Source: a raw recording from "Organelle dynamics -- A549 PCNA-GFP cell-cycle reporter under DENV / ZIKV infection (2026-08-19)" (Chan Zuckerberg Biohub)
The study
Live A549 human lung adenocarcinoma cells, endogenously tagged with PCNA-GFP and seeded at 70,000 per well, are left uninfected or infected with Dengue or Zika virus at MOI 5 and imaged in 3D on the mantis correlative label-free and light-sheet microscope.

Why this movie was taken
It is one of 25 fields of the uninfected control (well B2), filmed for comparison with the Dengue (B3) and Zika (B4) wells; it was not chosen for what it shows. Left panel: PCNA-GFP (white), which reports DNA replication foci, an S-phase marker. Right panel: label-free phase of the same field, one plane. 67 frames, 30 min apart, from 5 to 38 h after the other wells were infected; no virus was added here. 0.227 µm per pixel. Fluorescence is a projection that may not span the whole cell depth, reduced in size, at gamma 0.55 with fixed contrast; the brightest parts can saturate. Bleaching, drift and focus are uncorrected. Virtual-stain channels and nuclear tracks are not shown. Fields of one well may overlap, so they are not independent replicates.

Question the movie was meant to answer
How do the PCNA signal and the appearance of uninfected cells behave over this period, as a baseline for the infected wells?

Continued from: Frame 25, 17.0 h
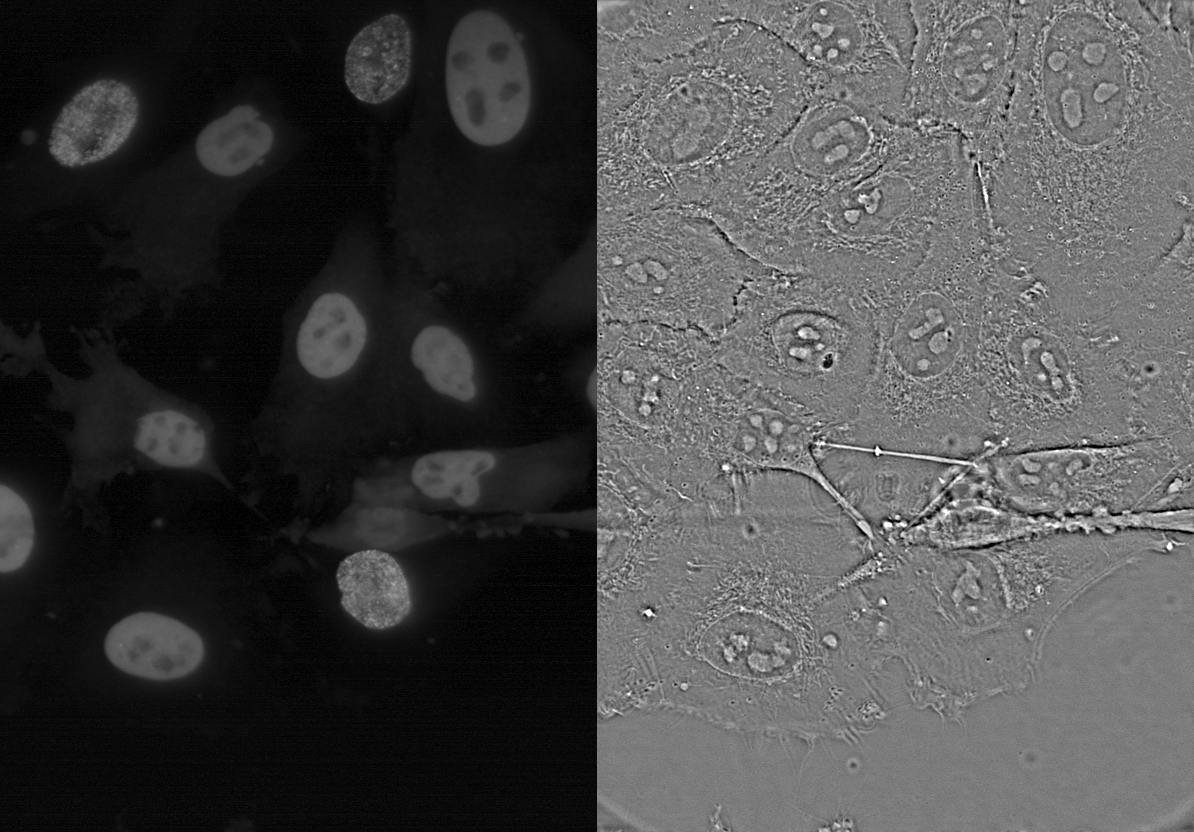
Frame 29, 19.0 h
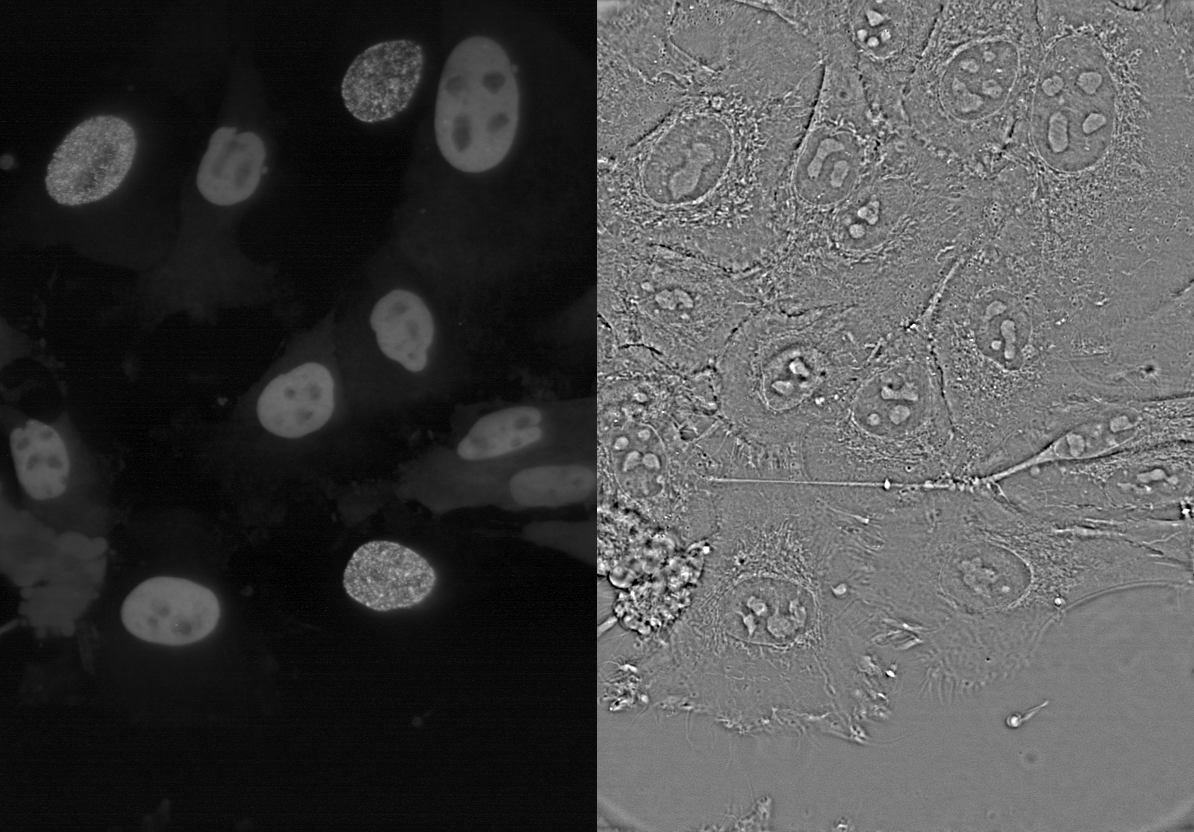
The left-edge G2 cell enters mitosis, but its outcome is still open. Its PCNA is nuclear at 18.0 h. By 18.5 h the cell is a large sphere filled evenly with dim PCNA, so the envelope opened within 30 minutes, about 3 h after its late foci vanished. By 19.0 h it is a mass of large blebs with no PCNA-positive nuclei. This could be the cortical blebbing of late mitosis or early cell death, and only respreading would decide. The lower-left cell lost most of its foci at the same time yet stays in interphase with smooth PCNA, so G2 length varies.

The irregular body seen at 17.0 h was indeed dividing: paired daughters are distinguishable by 17.5 h and PCNA refills their nuclei as they flatten, one moving toward the field edge.

The older sisters separate further, stretching a thinning line whose midbody-like bead persists 6.5 h after anaphase. The strongly lobed nucleus becomes smoother. Three nuclei keep replicating, with foci near the free edge brightening slightly.

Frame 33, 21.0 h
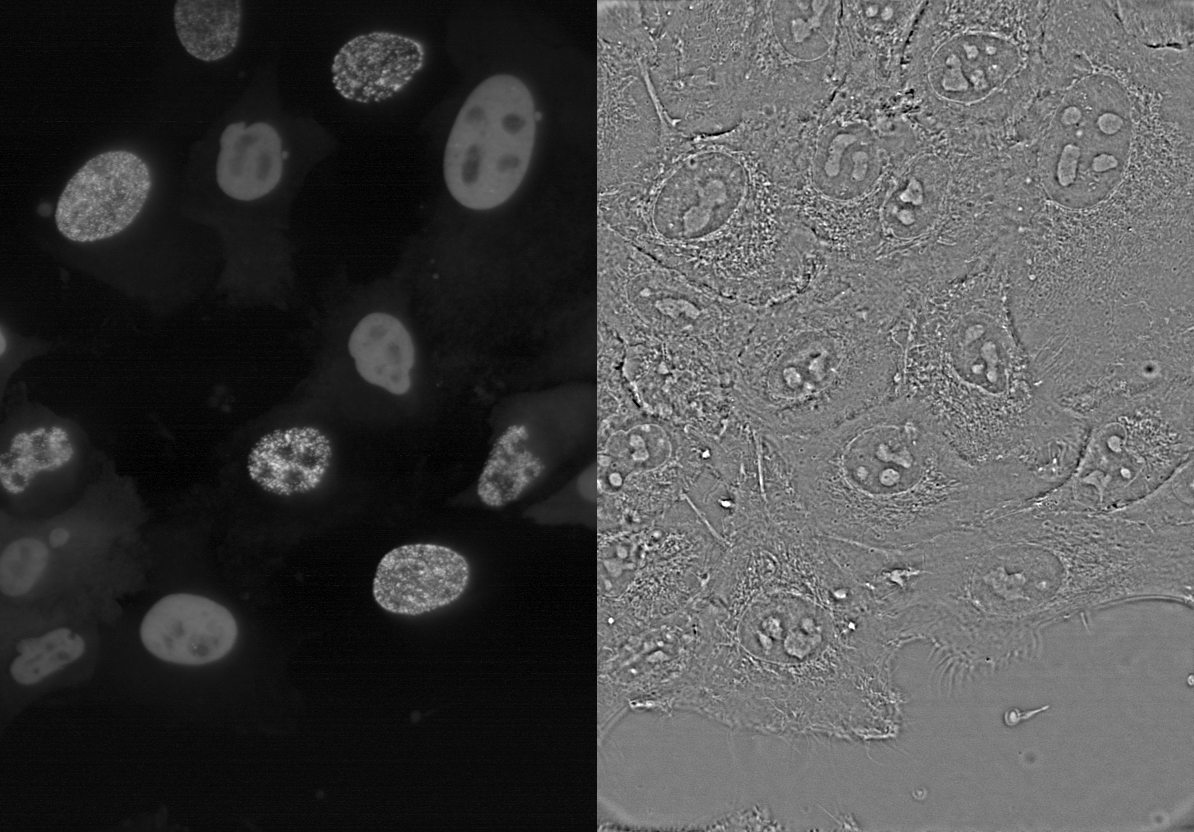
Three cells enter S phase, and two are probably sisters. The two nuclei at the ends of the long bridge, smooth at 19.5 h, both show faint PCNA puncta by 20.0 h and bright foci by 21.0 h. Born around 12.5 h, they spent roughly 7.5 h in G1 and started almost together, perhaps because they inherited similar levels of cell-cycle regulators. The central nucleus follows, with a few weak foci at 20.5 h and many bright ones by 21.0 h, while its nucleoplasm darkens: clamps are probably drawn from the diffuse pool onto DNA. It is a daughter of the first division at 5.5 h, so its G1 lasted about 15 h, twice theirs. The sisters' bridge is visible at 20.0 h but gone by 20.5 h, so it was probably severed.

The blebbing cell was dividing, not dying: two bodies separate by 19.5 h, then respread with PCNA-positive nuclei, one beside a small body that may be a micronucleus.

The nucleus that entered S phase at 9.0 h, now near the upper edge, has fewer, brighter foci, suggesting mid-to-late S after 12 h of replication. The lower-left G2 cell still has not divided, 4 h after its last puncta faded.

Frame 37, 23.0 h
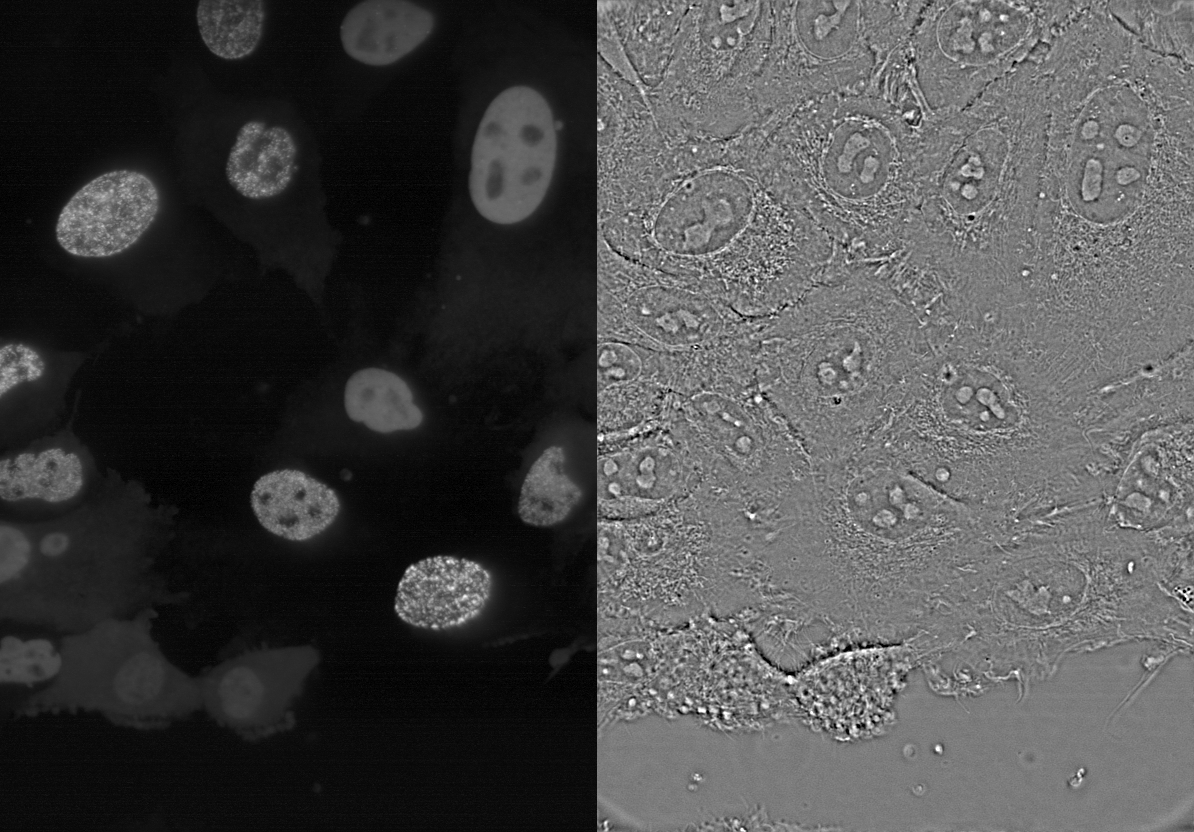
The lower-left G2 cell finally divides. PCNA is nuclear at 21.5 h but fills a contracted, still-angular cell by 22.0 h, so its envelope opened about 5 h after its last puncta faded and before rounding was complete. Retraction fibres keep it anchored at the free edge. By 22.5 h it is an elongated, blebbing body, and by 23.0 h two daughters joined at a narrow neck are re-importing PCNA, with much still cytoplasmic.

The upper-edge nucleus that entered S phase at 9.0 h completes it: its foci become few and very bright by 22.0–22.5 h, then the PCNA is smooth by 23.0 h, so replication took about 14 h. The nucleus with a small bud stays smooth through 22.5 h and fills with foci by 23.0 h, entering S from G1.

In the central nucleus and both sisters, the clumped foci of 21.0 h become finer and more evenly spread, with brighter nucleoplasm, probably as replication extends to more domains and the PCNA pool recovers. The free-edge nucleus, about 11.5 h into S, gains brighter foci along its rim, suggesting mid-S copying of peripheral chromatin.

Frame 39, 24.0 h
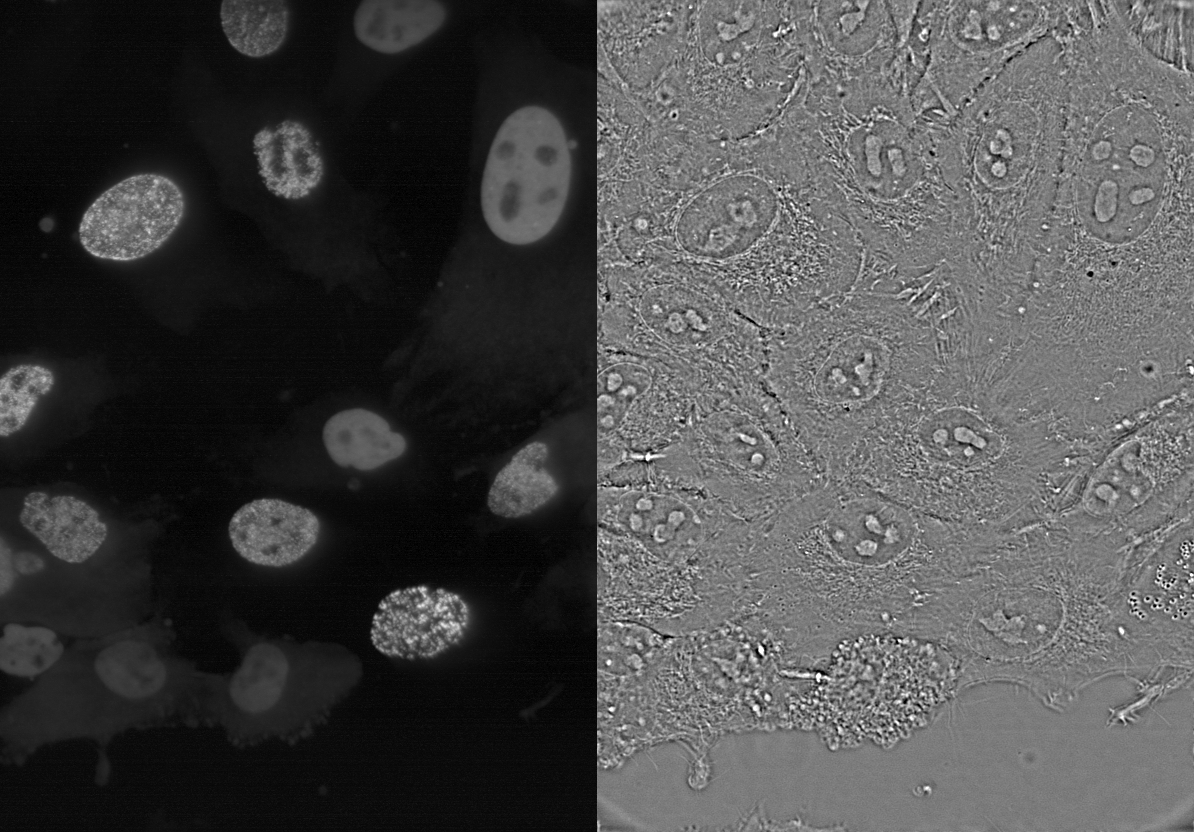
The replicating cells continue through S phase. In the free-edge nucleus, about 12.5 h after entry, PCNA gathers into fewer, larger, very bright foci by 24.0 h, suggesting it is passing from mid to late S as clustered heterochromatin is copied. The large oval nucleus, about 9 h in, gains a bright PCNA rim around fine internal foci, fitting mid-S copying of chromatin beneath the nuclear envelope. The budded nucleus, newly in S, condenses its signal into clumps against darker nucleoplasm by 23.5 h, as the central nucleus did after entry; clamps are probably again drawn from the free pool. The upper-edge nucleus that finished replicating at 23.0 h stays smooth, supporting G2.

The newest daughters, now in G1, spread along the free edge as PCNA concentrates further in their nuclei, though a cytoplasmic pool remains. Their neck narrows to a thin bridge, visible in phase at 24.0 h, so abscission is unfinished.

A cell packed with refractile granules, perhaps lipid droplets or vacuoles, moves in at the right; uninfected cells can therefore show this too.

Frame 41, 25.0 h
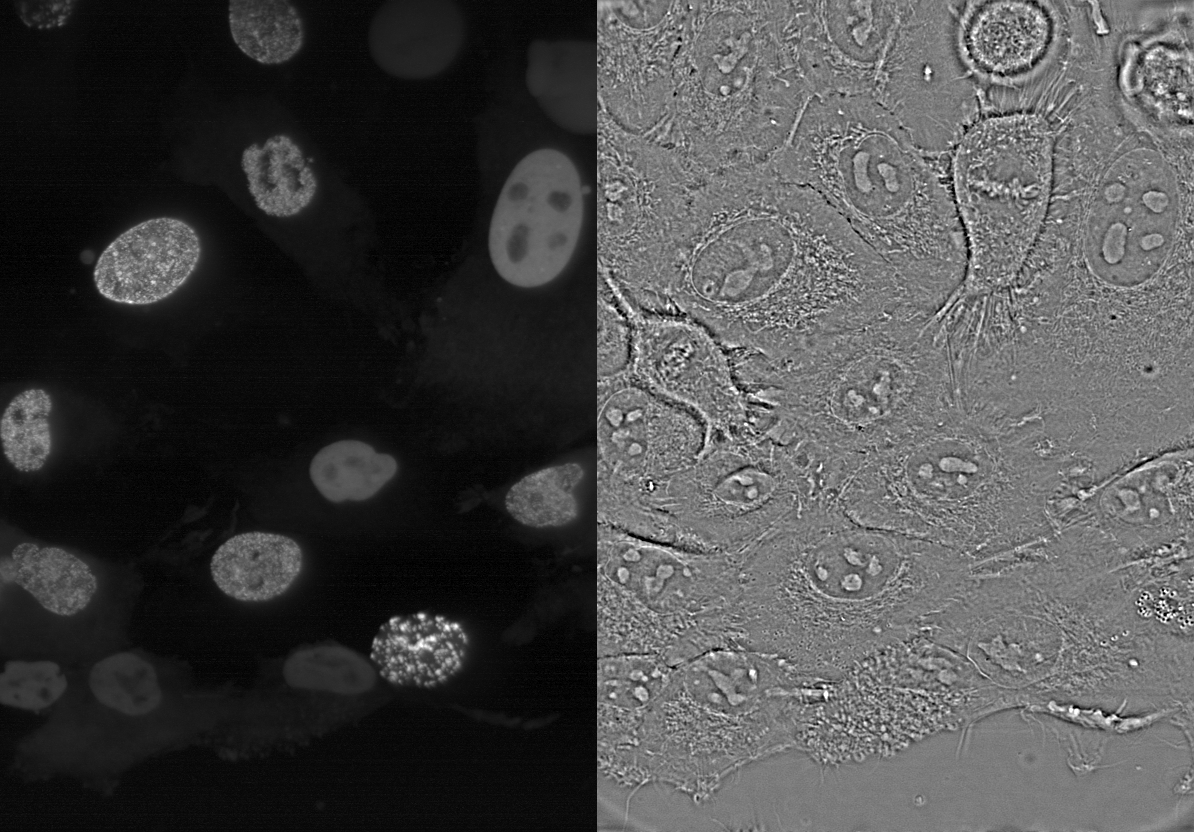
Four cells contract or round up within the hour, and two of them lack visible PCNA. The clearest, between the budded nucleus and the large smooth one, had intact nucleoli at 24.0 h. They break into granular texture by 24.5 h, and by 25.0 h a chromosome plate crosses the contracting cell, still angular and held by retraction fibres, so it has reached metaphase. Lack of PCNA signal therefore does not mean a cell has left the cycle; this one is probably untagged or too dim to detect. A second PCNA-negative cell, at the left, also had nucleoli at 24.0 h and lost them by 24.5 h; by 25.0 h it has shrunk around clumped chromatin, fitting entry into mitosis.

Among tagged cells, the one at the top that finished S phase at 23.0 h still holds PCNA in its nucleus at 24.5 h as it contracts; by 25.0 h PCNA fills a sphere, so the envelope opened after a G2 of only about 2 h. A neighbour moving in beside it is also rounded, with diffuse PCNA, and is probably mitotic.

The free-edge nucleus now has large, separate, very bright foci on darker nucleoplasm, strengthening late S. The newest daughters flatten and move apart, still linked by a bridge.

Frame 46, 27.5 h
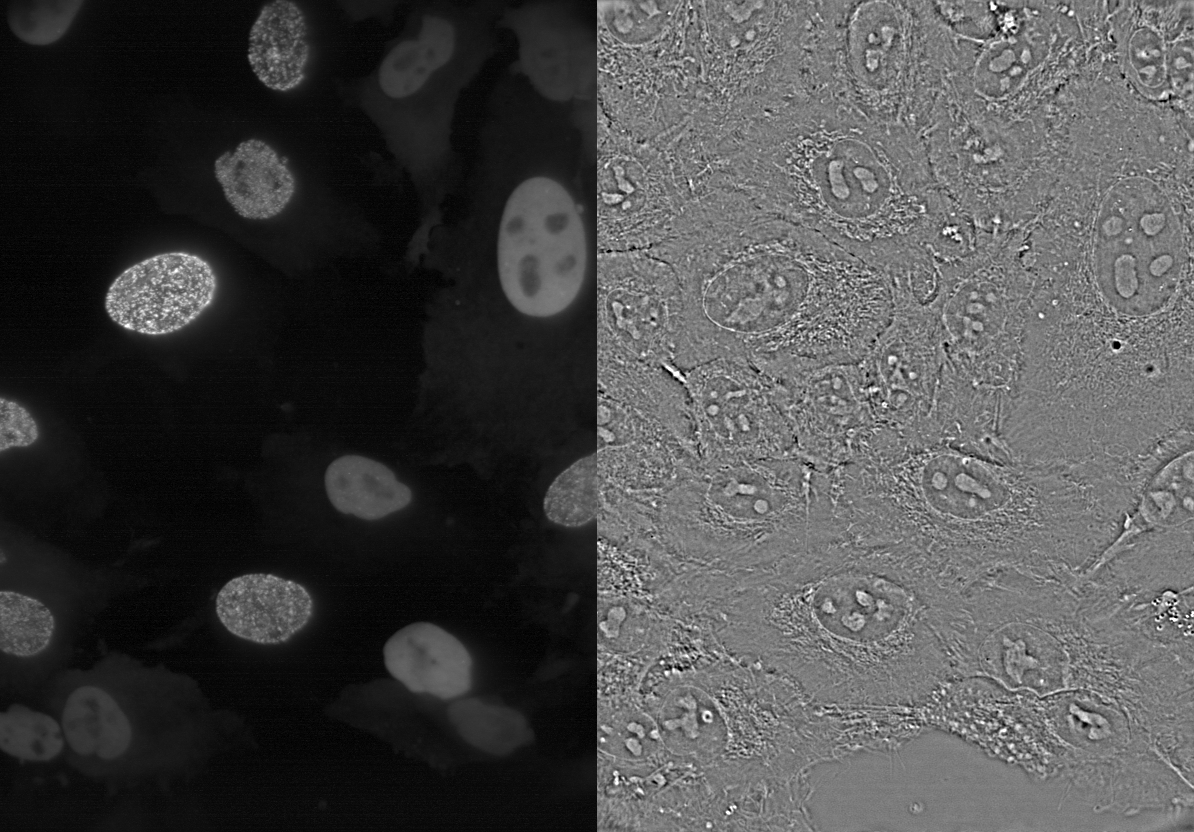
The free-edge cell finishes copying its DNA. Its large PCNA foci thin from 25.5 h, leave scattered spots in brighter nucleoplasm at 26.0 h and one or two at 26.5 h, and are gone by 27.0 h. Having entered S phase around 11.5 h, it spent about 15 h replicating. PCNA is probably released into the nucleoplasm as the last clustered replicons complete. A nucleus cut by the upper-left field corner also turns smooth by 26.5 h, while another at the upper edge keeps its foci. The budded nucleus changes from clumps to finer, more even foci, and the large oval one brightens but keeps replicating.

Cells without visible PCNA divide too. The metaphase cell seen at 25.0 h gives two flattened daughters with nucleoli by 26.0 h. Another loses its nucleoli by 26.0 h, forms a plate at 26.5 h, and yields two small nuclei by 27.5 h. The left-hand cell respreads at 25.5 h, and by 26.0 h two small neighbouring cells with re-forming nucleoli lie in its place, so it too probably divided, although no edge-on plate was seen.

The tagged sphere at the top splits by 25.5 h, then PCNA refills a daughter nucleus.

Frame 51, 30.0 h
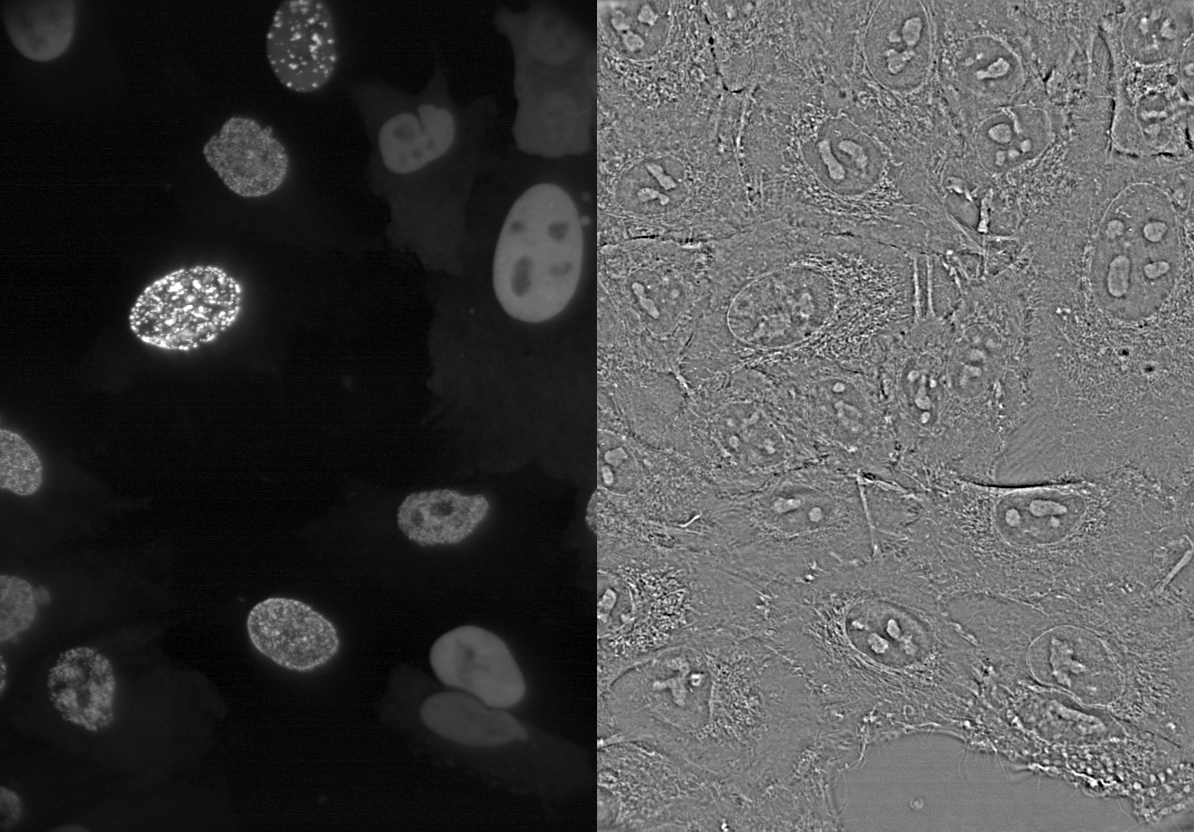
Two cells enter S phase as two others near its end. The pointed nucleus mid-field, smooth at 27.5 h, carries faint PCNA puncta by 28.0 h and bright clumps by 28.5 h; the lower-left nucleus does the same between 29.0 and 29.5 h. Both are daughters seen being born, so both were in G1, but for very different times: about 17 h for the pointed nucleus, from the division at 11.0 h, and about 6.5 h for the lower-left one, from the division at 22.5–23.0 h. The pointed nucleus's clumps then become finer and more even by 30.0 h, repeating the early-S sequence seen in the central and budded nuclei.

The large oval nucleus, about 15 h after S entry, gathers PCNA into larger, very bright foci along its rim and inside, while the nucleoplasm between them darkens. This suggests a shift from mid to late S, with clamps concentrating on clustered heterochromatin. The replicating nucleus at the upper edge is further along: its foci separate by 29.0 h and dwindle to scattered spots in brighter nucleoplasm by 30.0 h, so PCNA is probably being unloaded as the last domains finish.

The free-edge cell remains in interphase with smooth PCNA 3 h after replication, consistent with G2.

